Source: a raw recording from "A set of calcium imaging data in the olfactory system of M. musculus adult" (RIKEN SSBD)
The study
The authors use in vivo two-photon GCaMP imaging at several levels of the adult mouse olfactory system (sensory neuron cell bodies, their axon terminals in glomeruli, mitral/tufted cells) to compare activity during nasal airflow and during odors.

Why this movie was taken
It is one of a series of repeated trials at airflow rates 100, 200 and 300 (probably mL/min); this is rate 100, field anterior1, trial 1. It films mitral/tufted cell dendrites in olfactory bulb glomeruli; the GCaMP variant is not recorded. Both panels show the same 509 x 509 µm field (1.99 µm per pixel). Left: fluorescence in gray, fixed contrast, lightly smoothed. Right: dF/F against the mean of 0-9 s, 4 µm blur: black no change, red +30%, yellow +80%, white +150% or more, blue -25%, cyan -50%. There are 104 frames, 0.429 s apart, from 0.0 to 44.2 s of a 45 s recording, with a 3-frame running mean. Stimulus times are not recorded; onset near 13 s is only inferred from sampled trials of the series, and the end is unknown. Motion and bleaching are uncorrected and detector offset is not subtracted. Single sniffs cannot be resolved; fast flicker or banding may be aliasing.

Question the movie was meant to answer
Does the dendritic calcium signal in glomeruli change during nasal airflow at this rate and, if so, where, when and in which direction?

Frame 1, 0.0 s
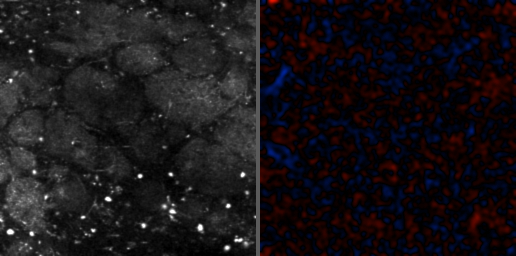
The tufts of mitral and tufted cells fill this patch of olfactory bulb, each packed into a glomerulus, seen here as rounded, finely textured territories roughly 50 to 150 µm across. The darker seams between them probably hold unlabelled periglomerular cells, glia and blood vessels. In mice generally, the sensory neurons expressing one odorant receptor send their axons to one or a few glomeruli per bulb and release glutamate onto these dendrites. Local periglomerular and short-axon cells shape that input, largely by inhibition. GCaMP reports the resulting dendritic calcium, from synaptic entry and from spikes spreading back into the tuft.

The experiment asks whether airflow alone moves that calcium. Many sensory neurons are known to respond to mechanical pressure as well as odor, so flow could excite some glomeruli, while inhibition could push others below their resting level.

For now the network appears to be at rest. Glomeruli differ in resting fluorescence, which may reflect expression or depth as much as tonic activity. The dF/F map shows only weak, mixed-sign speckle that does not fill out whole glomeruli. The slightly negative streaks along a few glomerular borders could be small tissue shifts. The compact bright spots need not be active neurons, since brightness alone does not show calcium signaling.

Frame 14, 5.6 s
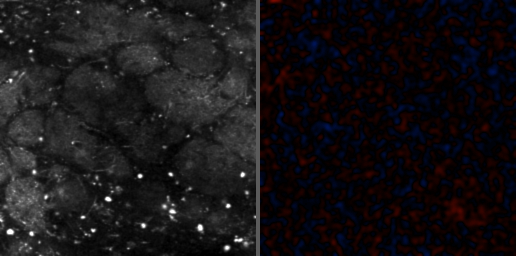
The bulb is still in its baseline state, but individual glomeruli are not silent. Weak calcium fluctuations, well below 30%, take the shape of whole tufts. One small glomerulus is slightly raised at 0.9 s, below its mean at 2.6 s and faintly raised again at 4.7 s. The round glomerulus and its oval neighbour are both raised at 1.7 s and have largely faded by 2.6 s. At 5.6 s there is only a faint patch over a dim territory on the opposite side. This refines my earlier picture of a network at rest.

Each tuft pools many dendrites sharing one sensory input and coupled to each other, so weak shared drive could move a glomerulus as a unit. The drive is probably spontaneous or breathing-linked, but this sampling cannot separate the two, and slow waxing may be aliased. Small focus shifts remain possible. The border streak flipping from negative to weakly positive fits tissue movement better than signaling. No glomerulus holds a lasting change.

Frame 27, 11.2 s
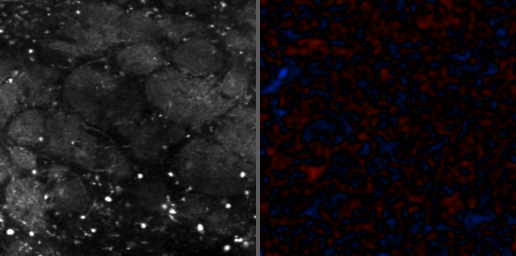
The mitral and tufted dendrites are still in their baseline regime, with no lasting calcium change that fills a glomerulus. One small glomerulus beside the larger round one drops below its mean at 8.6 s, is only patchily low at 9.4 s and is back by 10.3 s. A brief lull in sensory drive or a pulse of local inhibition could do this, though one dip cannot tell them apart.

Much of the field is slightly low at 8.6 s and slightly high at 10.3 s. This swing could be shared breathing-linked input, but brain movement or aliasing could produce it too.

The border streak stays weakly positive to 7.3 s, then turns negative and remains so through 11.2 s, while the bright fibres there fade. They have probably slipped out of focus, so this is not convincing inhibition. A weak rise in an elongated strip and a small territory, present at 10.3 and 11.2 s, may share that cause. Nothing yet resembles an airflow response, consistent with the inferred onset near 13 s.

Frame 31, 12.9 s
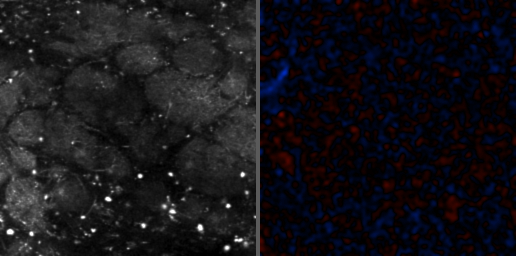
The mitral and tufted dendrites have not entered a sustained airflow response by 12.9 s; they still show brief, local calcium fluctuations. The clearest is in the small glomerulus next to the round one, probably the same tuft that dipped at 8.6 s. Its calcium rises weakly across most of the tuft at 11.6 s, holds at 12.0 s, shrinks at 12.4 s and is only patchy by 12.9 s. A short burst of shared sensory input could cause this, perhaps breathing-linked, and so could a release from local inhibition. Frame averaging may stretch a briefer event, and the rise is too small and short-lived to tie to flow.

The border streak stays negative throughout, which still suits displaced fibres better than inhibition. The small territory raised at 11.2 s fades by 11.6 s and the elongated strip shrinks and fades by 12.9 s, so my suggestion that they shared the streak's cause now looks weaker.

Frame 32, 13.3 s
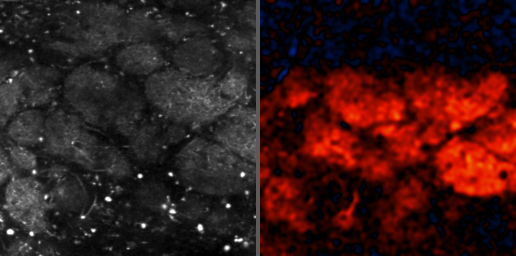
The mitral and tufted dendrites abruptly load with calcium in many glomeruli at once, the first response that fits the inferred airflow onset. Signals fill whole tufts while the seams between them rise less, so this is not simple brain movement. The large glomerulus at one side rises most, roughly 25 to 40%, and several neighbours reach about 20%. The small tuft that flickered earlier reaches about 10% and its round neighbour barely changes. A curved process beside a dim glomerulus also brightens, probably a dendrite carrying the same activity.

A synchronous glutamate volley from flow-sensitive sensory neurons is the likely drive, though residual odor or a changed sniff could do the same. The compact bright spots in the strongest tuft stay unchanged, supporting the view that they are not active neurons.

The quiet upper glomeruli were probably scanned just before onset, as the response has a straight upper edge. Frame averaging understates the amplitude and can show the rise up to one frame before it truly began.

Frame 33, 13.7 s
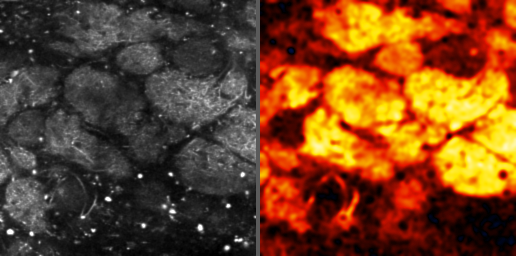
The airflow-timed volley, if that is its source, has now recruited most of the field, with dendritic calcium more than doubling within one frame to about 50-110% above baseline in many tufts. The upper glomeruli, quiet at 13.3 s, have joined at similar strength, which supports the idea that they were scanned just before onset. The running mean smears the rise, so its true speed is hidden.

Recruitment is broad but selective. The large glomeruli at one side rise most, to about 90%, and the upper oval one more modestly, to about 50%, while its dim round neighbour and the round tuft on the opposite side stay at only about 10%. Their sensory neurons may respond weakly to this stimulus, or local inhibition may cancel the drive; no tuft falls clearly below rest. In other work, airflow drives sensory axons in about half of glomeruli, to differing degrees (PMC13116878). Around another unresponsive, dim glomerulus, curved fibres brighten while its interior does not, so they are probably dendrites of cells serving other glomeruli. The weaker rise in the seams may be partly scattered or out-of-focus light.

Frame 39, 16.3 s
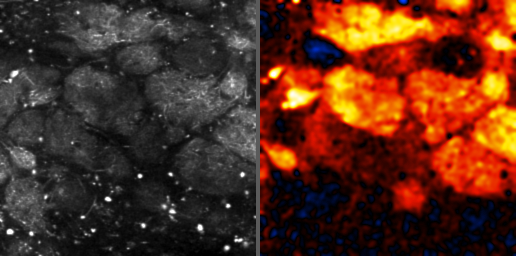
The mitral and tufted dendrites reach their calcium peak, then decline at glomerulus-specific rates. Many tufts approach or exceed 150% above baseline at 14.2-15.0 s, the top of the display scale. The lower peripheral tuft and nearby curved fibres fade first, mostly by 15.4 s, and this shared timing fits common drive. The lobed tuft above them falls from about 150% to 20% by 16.3 s, whereas the large central tuft stays near 50% and the uppermost near 80%. The small oval tuft that flickered before onset peaks slightly later, at about 100% near 15.0 s.

Receptor adaptation, differing sensory drive and growing local inhibition could all sharpen this pattern; without a known offset, the decline may also follow the stimulus ending. A dim territory beneath the uppermost tuft rises to about 40%, then falls below baseline at 15.9-16.3 s, possibly through lateral inhibition. The field slips sideways by under half a micrometre here, too little to cause that dip, though a focus change remains possible.

The dim round glomerulus rises to about 40% at 14.6 s and is back below 10% by 15.9 s; scattered light may contribute. Its counterpart, the round tuft on the opposite side, barely rises, to about 13%.

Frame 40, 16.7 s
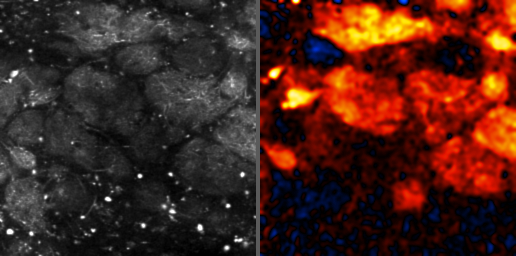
Calcium keeps draining from most mitral and tufted dendrites, but glomeruli are letting go at different rates. The large central tuft falls from roughly 50% above baseline to 30%, the broad tuft beside it drops by a similar amount, and the small oval tuft on the opposite side falls from about 60% to 40%, while the uppermost tuft loses only about a seventh, from 80% to just under 70%. Because all of them carry the same indicator, slow GCaMP decay alone does not easily explain the spread. The uppermost tuft is probably still being driven, although differences in calcium buffering could contribute.

As the broad tuft dims, its calcium becomes uneven: a curved band and a thin process running into a small lobe stay higher than their surroundings. These may be thick dendrites clearing calcium slowly, or individual cells still firing.

The dim territory under the uppermost tuft remains about 10% below baseline, so its dip is not single-frame flicker; inhibition and focus change both remain possible. The dim round glomerulus and the lower peripheral region turn only patchily negative, too weakly to call suppression.

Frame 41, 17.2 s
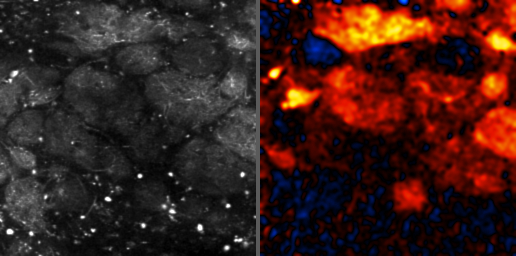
Dendritic calcium is now separating glomeruli into two groups: those that have almost let go and those still holding. The broad tuft falls from about 30% to just under 20% above baseline, the large tuft below it to about 15%, and the central tuft to about 20%. The small oval tuft on the opposite side loses nearly half its signal in one step, to about 22%. The uppermost tuft and a small lower tuft barely change, and the small bright cluster on the opposite side dims but stays above most others. A loss of sensory drive affecting all glomeruli equally would not easily leave this pattern, so continued input or slower local calcium clearance probably sustains the holders.

Inside the broad tuft, the curved band and a compact spot along it outlast their surroundings, while the thin process and its lobe fade with the rest. The band is therefore probably a separate dendrite, either still active or slow to clear calcium, though slight fibre displacement could mimic it.

The dim territory beneath the uppermost tuft stays below baseline, with its cause still unresolved.

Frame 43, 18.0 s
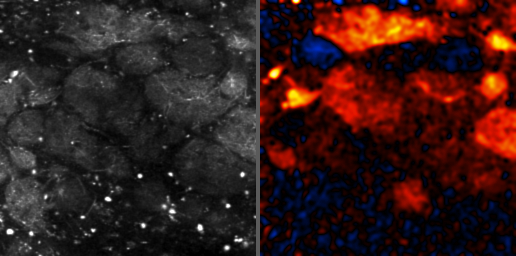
Mitral and tufted dendrites now diverge in direction as well as speed: most tufts lose more calcium, while the dim round glomerulus sinks slightly below its resting level. Its dip at 18.0 s has filled more of the tuft, but it averages only about 3-4%, deepening to about 8% in places. A drop shaped like the glomerulus, beside tufts that remain elevated, fits weak lateral inhibition through local interneurons or withdrawn tonic drive, though focus drift could contribute. The dim territory under the uppermost tuft is lower, at about 12% below rest.

The broad tuft and the large tuft below it drain toward baseline, reaching about 16% and 9%, apart from the curved band and its spot, which persist and still suggest a separate dendrite. The uppermost tuft, a holder until now, falls from about 60% to 45%, so its drive is probably weakening. The small bright cluster opposite dims a little, and the central tuft's decline has stopped near 20%. The small oval tuft, almost empty at 17.6 s, turns upward to about 20% at 18.0 s; clearance cannot do that, so it has probably received a fresh burst of input or a release from inhibition.

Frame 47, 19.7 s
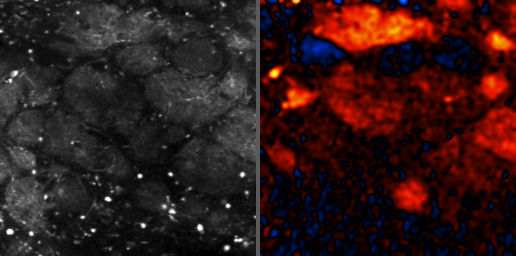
Most mitral and tufted dendrites are still shedding calcium, but several tufts reverse on their own schedules. The small oval tuft on the opposite side climbs to about 35% at 18.9 s, then drops to 18% by 19.7 s. The small round tuft above the broad one likewise swells to about 50% near 18.9 s and falls to 30%. The uppermost tuft dims to about 33% at 18.9 s and then regains 40%. One small lower tuft strengthens slowly, from about 19% to 25%. Slow clearance or indicator decay cannot produce rises, so these tufts are probably receiving fresh input or release from inhibition. Different timing in each argues against one change of focus or brightness; aliased rhythmic flow or breathing could still set the slow waves.

Elsewhere drive wanes: the small bright cluster opposite loses strength, and the central tuft, stable until about 18.9 s, fades to roughly 13%. In the broad tuft the curved band fades away, leaving its compact spot; this fits a slowly clearing dendrite.

The upper oval tuft, strongly excited earlier, slips just below rest from 18.4 s, by only about 2%, as its round neighbour's dip becomes patchier. Spreading inhibition or a post-response undershoot could explain it, as could drift.

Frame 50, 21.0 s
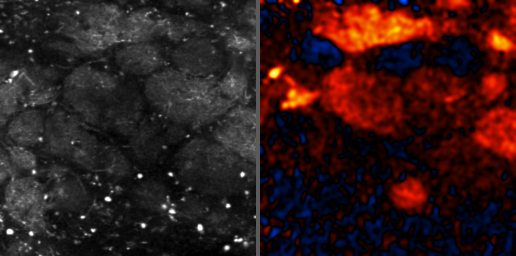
Mitral and tufted dendrites in some glomeruli are being driven again while others continue to fall, so the network is not simply relaxing to rest. The central tuft dips to about 11% at 20.2 s, then recovers across much of its territory to about 16% by 21.0 s. The neighbouring small cluster, its thin process and the bright fibre beside it also strengthen, mainly between 20.6 and 21.0 s. Clearance alone cannot reverse a decline, so renewed sensory input, perhaps breathing-linked, or waning inhibition is likely. The tissue's small sideways offset is steady through this interval, so displaced fibres do not easily explain the change.

The small oval tuft next to the round one moves oppositely, losing its rebound from about 14% to 5% by 21.0 s, which argues against a uniform brightness change. The upper oval tuft and its round neighbour sink more evenly below rest, to about 4%, favouring inhibition or undershoot, though focus drift remains possible. The uppermost tuft holds near 45% and the small lower tuft near 24%.

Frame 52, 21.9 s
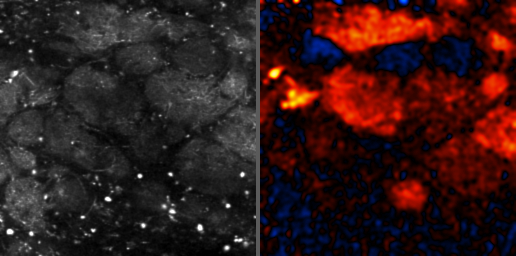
Calcium is weakly returning to mitral and tufted dendrites that had nearly let go, so the renewed drive now extends beyond the central tuft. That tuft climbs again, to about 20% above baseline and nearly 30% along its lower margin. The broad tuft gains slightly, the small round tuft above it reaches about 30%, and the large tuft below it rises from about 5% to 10% by 21.9 s. A graded rise that follows tuft territories suggests renewed sensory input, perhaps from continuing flow or breathing, or relief from inhibition. Aliased sniff-linked activity could also look like this slow wave.

The uppermost tuft meanwhile falls from about 45% to 35%. The upper oval tuft, its round neighbour and the dim territory under the uppermost tuft stay below rest, by about 6, 4 and 12%, with the round one now filled more evenly. Opposite changes in adjacent glomeruli argue against field-wide bleaching as the sole cause and fit lateral inhibition, though local focus drift remains possible. The small lower tuft holds near 24%.

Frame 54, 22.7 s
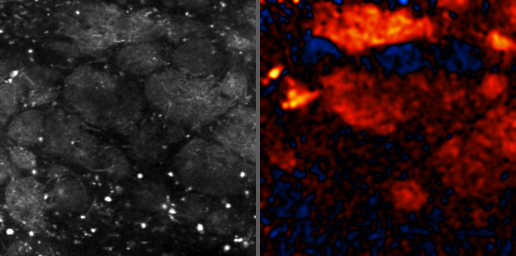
Mitral and tufted dendrites lose the recent calcium rebound in some glomeruli while others hold or gain, so the renewed drive was a brief pulse rather than a return to sustained excitation. The central tuft falls from about 20% to 15% above baseline, mostly between 22.3 and 22.7 s. The tuft at the field's edge beside the broad tuft drops earlier and more steadily, from about 27% to 17%, and the small round tuft above it dims mainly in the last frame. This staggered loss fits waning sensory input or returning inhibition, though aliased sniff-linked activity could look the same.

The uppermost tuft instead recovers from about 33% at 22.3 s to 38%, and a small tuft near it also strengthens. The small oval tuft next to the opposite round one gains weakly, to about 13%. The large tuft below the broad one holds near 10%. The small lower tuft, steady near 24% until now, slips to about 17%.

The upper oval tuft and its round neighbour stay below rest whether nearby tufts rise or fall, so their suppression does not simply track that local activity. Sustained inhibition, reduced tonic drive or drift remain possible.

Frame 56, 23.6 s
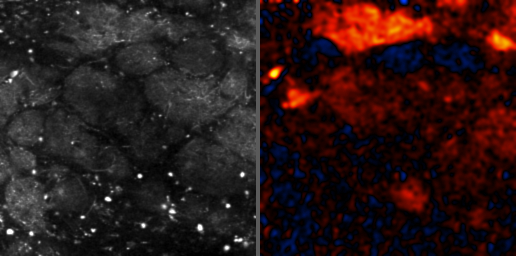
Mitral and tufted dendrites in most of the rebounding glomeruli give up their second calcium rise, while the uppermost tuft stays driven. The central tuft falls steadily from about 15% to 9% above baseline, losing its brighter lower margin. The large tuft below the broad one drops to about 6%, and the small round tuft above the broad one fades from about 22% to 9%. Losses spread over several tufts suggest that a shared drive is waning, perhaps breathing-linked or late flow input, with aliasing still possible.

The uppermost tuft rises to about 46% at 23.2 s and is back near 37% by 23.6 s, and the small tuft near it does much the same, so they probably receive stronger or longer-lasting sensory input. The small cluster beside the central tuft dims with it, while the nearby bright fibre, which brightened with the main response, still holds more than half again its resting signal. It is therefore probably an active dendrite rather than a merely displaced fibre, although the thin negative flank beside it does point to a slight shift.

The upper oval tuft and its round neighbour remain below rest, their cause still unresolved.

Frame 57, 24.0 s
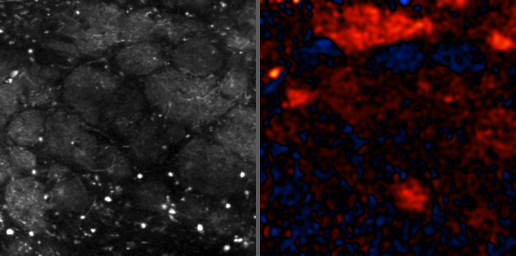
The mitral and tufted dendrites of the uppermost tuft now join the decline, so the drive that outlasted the second pulse is weakening there too. Their calcium falls across the whole tuft, from about 37% to 23% above baseline. The small tuft near it, the cluster beside the central tuft and the bright fibre dim in the same step, while the central tuft fades only slightly, to roughly 5%. A shared loss of sensory input, perhaps one phase of breathing-linked drive, fits this timing, but the uppermost tuft has dipped and recovered before, so this need not be its final release.

The small lower tuft instead regains a little strength, from about 15% to 18%, which argues against uniform dimming and suggests its own input or inhibitory balance.

The dim territory beneath the uppermost tuft sinks slightly further, to about 8% below rest, and its low area spreads. Less light scattered from its fading neighbour could contribute, as could inhibition or drift. The upper oval tuft and its round neighbour stay below rest.

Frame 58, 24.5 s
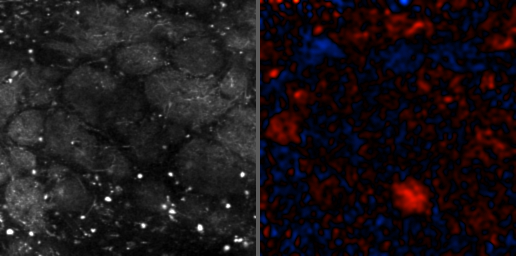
The mitral and tufted dendrites of the uppermost tuft now let go quickly, dropping from about 23% above baseline to about 5% and leaving mainly an elongated strip, perhaps a slowly clearing dendrite. The central tuft loses its last elevation, the cluster beside it shrinks to a spot and the bright fibre fades in the same step. This fits sensory drive being withdrawn from several glomeruli together. The airflow may have ended, but a breathing phase or stronger inhibition could do the same.

The round tuft on the opposite side moves the other way. It barely responded at onset and stayed near rest while its neighbours were excited, yet now it rises across its territory to about 11%, while the small oval tuft just below it is slightly under baseline. A rise that begins as excitation elsewhere collapses suggests release from inhibition or an off response. The small lower tuft stays near 19%, again arguing against uniform dimming.

The dim territory beneath the uppermost tuft and the upper oval tuft stay below rest. The former's low area spreads as its neighbour fades, so reduced scattered light, inhibition and drift all remain possible.

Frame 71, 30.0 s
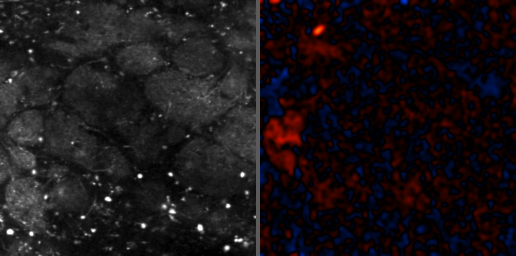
The mitral and tufted dendrites have mostly returned to resting calcium, leaving separate, local signals instead of a field-wide response. The uppermost tuft finishes emptying by 25.3 s. The small lower tuft holds near 20% until about 26.6 s, then declines to only a trace by 30.0 s. Two small territories beside it rise weakly around 27.5-28.3 s and fade again, which suggests brief local input.

The suppressed glomeruli also recover. The upper oval tuft and its round neighbour are near baseline from 27.5 s, so irreversible bleaching does not explain their dip, nor does the small sideways offset of the tissue, which persists. Fading inhibition or restored tonic drive would, though a focus change could too. The dim territory beneath the uppermost tuft goes further, to about 15% above rest at 29.2 s, perhaps as a rebound. A bright spot intensifying beside it keeps some tissue shift possible.

The round tuft on the opposite side, little excited at onset, keeps building to nearly 20% by 28.7-29.2 s and then slips to about 14%, a slow late rise that fits release from inhibition or an off response. The small oval tuft just below it, about 6% low at 25.3 s, rises to 10% by 30.0 s. The small round tuft above the broad tuft dips about 5% below rest from 29.2 s, through inhibition or slipping fibres.

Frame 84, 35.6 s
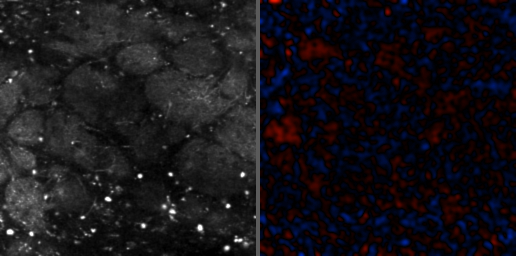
Mitral and tufted dendrites keep signaling in a few glomeruli although the field-wide response is over, and neighbouring tufts follow separate rhythms. The small oval tuft just below the opposite round one is raised by about 15% at 30.5-30.9 s, slightly below rest at 31.8-32.2 s, climbs to about 30% by 34.8 s and is almost empty at 35.6 s. The round tuft instead stays near 15-19% through 32.6 s, then declines to about 8%. Their shared elevation at 30.0 s was therefore probably overlap rather than common drive. The small oval tuft is the same one that flickered before airflow, so separate bursts of sensory input fit best, although changing local inhibition could gate them and sparse sampling hides any sniff rhythm.

The dim territory beneath the uppermost tuft strengthens again, to about 13% by 33.9 s, after its bright neighbouring spot has faded, so tissue shift now explains its rise less well. The once-suppressed dim round glomerulus rises weakly, to about 5% at 33.9-34.8 s, then returns to rest, so its dip has reversed. These late events are too local and unsynchronized to tie directly to airflow.

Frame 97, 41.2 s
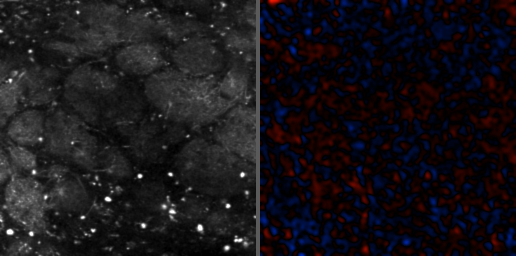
Two neighbouring glomeruli still signal on their own schedules while the rest of the field stays close to resting calcium. The mitral and tufted dendrites of the opposite round tuft recover slightly, from about 8% to 12% above baseline by 36.9-38.2 s, then fade to a trace by 40.3 s. The small oval tuft just below rises weakly, to about 10%, at 36.9 s, dips about 6% below rest at 38.2 s, rises to about 15-18% at 39.5-40.3 s and is almost empty by 40.8 s.

Repeated bursts in the small oval tuft, which also fluctuated before airflow, fit intermittent sensory input or local inhibitory gating better than a slowly clearing remnant of the main response. Their spacing could be an aliased breathing rhythm. The round tuft is already nearly empty while the small one is still raised, so a shared late loss of drive is unlikely.

The negative border streak fades by 41.2 s, which fits fibres slipping back into focus, and the dim territory beneath the uppermost tuft stays only weakly, patchily raised.

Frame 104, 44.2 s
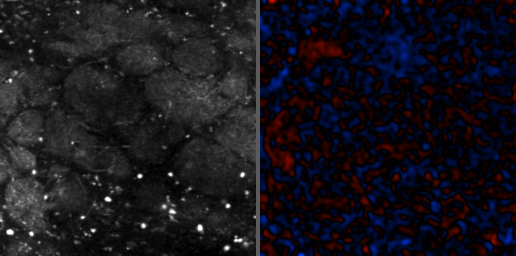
The mitral and tufted dendrites end the recording close to rest, with weak, local activity continuing in a few glomeruli. The opposite round tuft keeps only a trace, about 6% at 42.9-43.8 s and waning by 44.2 s. The small oval tuft just below it dips to about 5% under its baseline at 41.6-42.1 s, then rises to about 8% by 44.2 s. That dip-then-rise resembles the fluctuations of this same tuft before airflow, so intermittent sensory drive and local inhibition probably generate both, with breathing aliasing still possible.

The small round tuft above the broad one rises briefly, to about 8%, at 41.6-42.1 s. The dim territory beneath the uppermost tuft strengthens to about 9% after 42.9 s just as the border streak turns negative again, so tissue movement may contribute; the fibres' return to focus was only temporary. Tissue around the upper oval tuft also slips slightly low.

Overall, flow-timed excitation near 13 s was broad and glomerulus-specific, with weaker, reversible dips and a slow late rise in one little-excited tuft afterward; these frames cannot separate airflow from odor or altered breathing.

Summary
Each glomerulus gathers dendrites of mitral and tufted cells, whose calcium reflects glutamate from sensory axons, back-propagating spikes and inhibition by local interneurons. From 0 to 12.9 s the tufts stayed near rest, with fluctuations of 10% or less in single glomeruli. At 13.3 s many tufts loaded with calcium together, reaching 50-110% above baseline by 13.7 s and about 150% or more in many at 14.2-15.0 s. The dim round glomerulus reached only about 40% and a round tuft on the opposite side about 13%. Tufts then let go at different rates: most were below 25% by 18-20 s, while the uppermost tuft stayed near 35-45% until about 24 s and a small lower tuft near 20% until 26-27 s. Weaker rebounds came in single tufts at 18-19 s and more widely at 20.6-22 s. Meanwhile a dim territory sank about 13% below rest, and the upper oval tuft and its round neighbour about 4-6%, recovering by about 27-29 s. As the drive collapsed at 24.5 s, the opposite round tuft rose slowly to nearly 20%. Local fluctuations continued to 44.2 s. Shared sensory drive shaped by inhibition probably explains this pattern.

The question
Largely answered for where, when and in which direction. Dendritic calcium rises in most glomeruli from 13.3 s (13.7 s frame), peaks at 14.2-15.0 s and is largely gone by 25.3 s. The increase is broad but uneven, strongest in the large tufts. Decreases are fewer, weaker and later, in three territories beneath or near the uppermost tuft (19.7 and 24.0 s), and one weakly excited tuft rises only as the others empty. Three sister trials at this rate repeat the 13.3 s onset, the fall near 24 s, the dips and the late rise, so these are tied to the stimulus period; the sideways tissue offset is too small to make the dips. The movie does not establish airflow as the cause, because stimulus times are not recorded, and residual odor or altered breathing could act alike. One trial at this rate does not show rate dependence.

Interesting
1. The upper oval tuft rises at onset, then falls slightly below rest while the adjacent uppermost tuft stays high (19.7, 24.0 s). This could be lateral inhibition or an undershoot. High confidence in the dip, which recurs across trials, low in its cause. Test: locally block GABA receptors.

2. The round tuft on the opposite side is barely excited at onset, then rises from about 24.5 s to nearly 20% and fades over some 15 s. It may be released from inhibition or show an off response. High confidence in the event, low in the mechanism. Test: image its sensory terminals and dendrites together, varying flow duration.

3. The small oval tuft just below that round one fluctuates before airflow, rebounds at 18.9 s and bursts again at 30.5, 34.7 and 39.5-40.3 s, while its neighbour changes slowly. Outside the main response these fluctuations do not line up consistently across sister trials, so they may be spontaneous input or inhibitory gating. Moderate confidence, since aliasing could distort timing. Test: faster imaging with respiration recording, and naris occlusion.

